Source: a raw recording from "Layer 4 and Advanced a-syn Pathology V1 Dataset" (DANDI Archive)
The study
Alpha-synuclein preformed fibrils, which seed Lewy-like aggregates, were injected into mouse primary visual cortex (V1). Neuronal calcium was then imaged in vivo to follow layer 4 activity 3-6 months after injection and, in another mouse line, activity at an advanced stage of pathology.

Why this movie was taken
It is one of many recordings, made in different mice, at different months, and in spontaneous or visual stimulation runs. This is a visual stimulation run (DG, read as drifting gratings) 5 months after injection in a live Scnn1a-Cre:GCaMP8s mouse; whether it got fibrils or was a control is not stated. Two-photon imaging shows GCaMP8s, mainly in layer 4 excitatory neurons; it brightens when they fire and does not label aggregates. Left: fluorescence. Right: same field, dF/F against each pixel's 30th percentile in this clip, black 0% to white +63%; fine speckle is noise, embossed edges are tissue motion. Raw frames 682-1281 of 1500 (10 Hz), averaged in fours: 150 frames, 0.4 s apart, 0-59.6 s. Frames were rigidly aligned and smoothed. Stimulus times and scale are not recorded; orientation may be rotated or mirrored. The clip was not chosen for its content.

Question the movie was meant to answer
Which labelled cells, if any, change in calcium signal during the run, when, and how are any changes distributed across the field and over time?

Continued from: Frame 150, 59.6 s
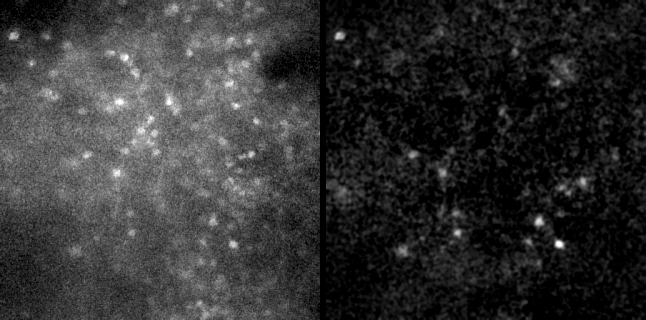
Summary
Layer 4 excitatory neurons receive thalamic input and excite one another and layer 2/3. When they spike, calcium enters and brightens GCaMP8s, then pumps and buffers clear it. Here, a few scattered neurons were active at a time and the active set kept changing. The initially brightest neuron fired over 0-2.4 s and again near 5.2, 15.6, 21.2-25.6 and 29.6 s. The chain's brightest cell was strong over 6.8-8.4 and 21.6-24.8 s, and a lower-field neuron had bouts near 9.2, 13.6, 21.2 and 25.2 s. These cells were weak or silent after about 31 s, when others took over: an upper-edge cell strong from 35.2 to 44.0 s, two cells below the central cluster near 38 s, and a neuron away from the vessel from 40.8 to 47.2 s. A lower-field group was recruited over 53.2-54.8 s, and its neighbour remained strong to 59.6 s. The handover coincides with a lasting change in the imaged plane between about 29 and 35 s, also seen in cells that never fire, so part of it is probably a focus shift. Diffuse signal swung repeatedly, probably mixing neuropil activity with focus or brightness shifts.

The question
The movie answers this partly. Many labelled neurons clearly change: single cells rise about 40-60% above their surroundings, some past the display ceiling, for bouts from under a second to almost 9 s, at staggered times and across most of the field. The firmest evidence is cells that stand out while the background is low: the lower-field neuron at 10.0 s, the neuron away from the vessel at 45.2-45.6 s, and the sustained lower-field neuron at 57.2-58.0 s. I saw no population-wide burst: the most cells active together was no more than random shifting of their traces in time produces. The diffuse signal, by contrast, rises and falls together across all four quarters of the field, within about 15% of its mean and with no regular period. Swings of similar size occur in other grating runs from this mouse and another, so they are not evidence of a special state here. Comparison of cells before and after 29-35 s is confounded by the plane change. Without stimulus times or treatment identity, visual drive and any effect of alpha-synuclein cannot be judged.

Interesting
1. Adjacent neurons often fired separately: the chain's brightest cell at 6.8 s, and its end cell at 52.0 s. Across the active cells, pairwise correlation averaged near zero at every distance. This could reflect the intermixed tuning of mouse V1, although weak local clustering of tuning is reported in layer 2/3 (PMC4974656). I am fairly confident of the separation, but not of its cause. Test with the stimulus log, tuning curves and longer recordings.

2. Bout length varied widely, from short flares (0.4-0.8 s) to the upper-edge cell's nearly 9 s. Cells may differ in tuning, adaptation or excitability. Confidence is moderate, because focus shifts can change signal in small structures (shown for synapses in PMC7318612) and could lengthen some responses. Test with repeated identical gratings, spike inference, a focus reference and control mice, with pupil and running records to assess arousal.

3. The initially brightest neuron stayed bright in raw fluorescence at 10.0, 28.4 and 45.2 s while its dF/F was modest. This could mean high indicator expression, raised resting calcium or persistent firing absorbed into its baseline. Its raw signal often exceeds the display range, so its true level is not readable here. Test with z-stacks for nuclear filling, a calcium-insensitive reference label, targeted electrical recording and later histology for aggregates.

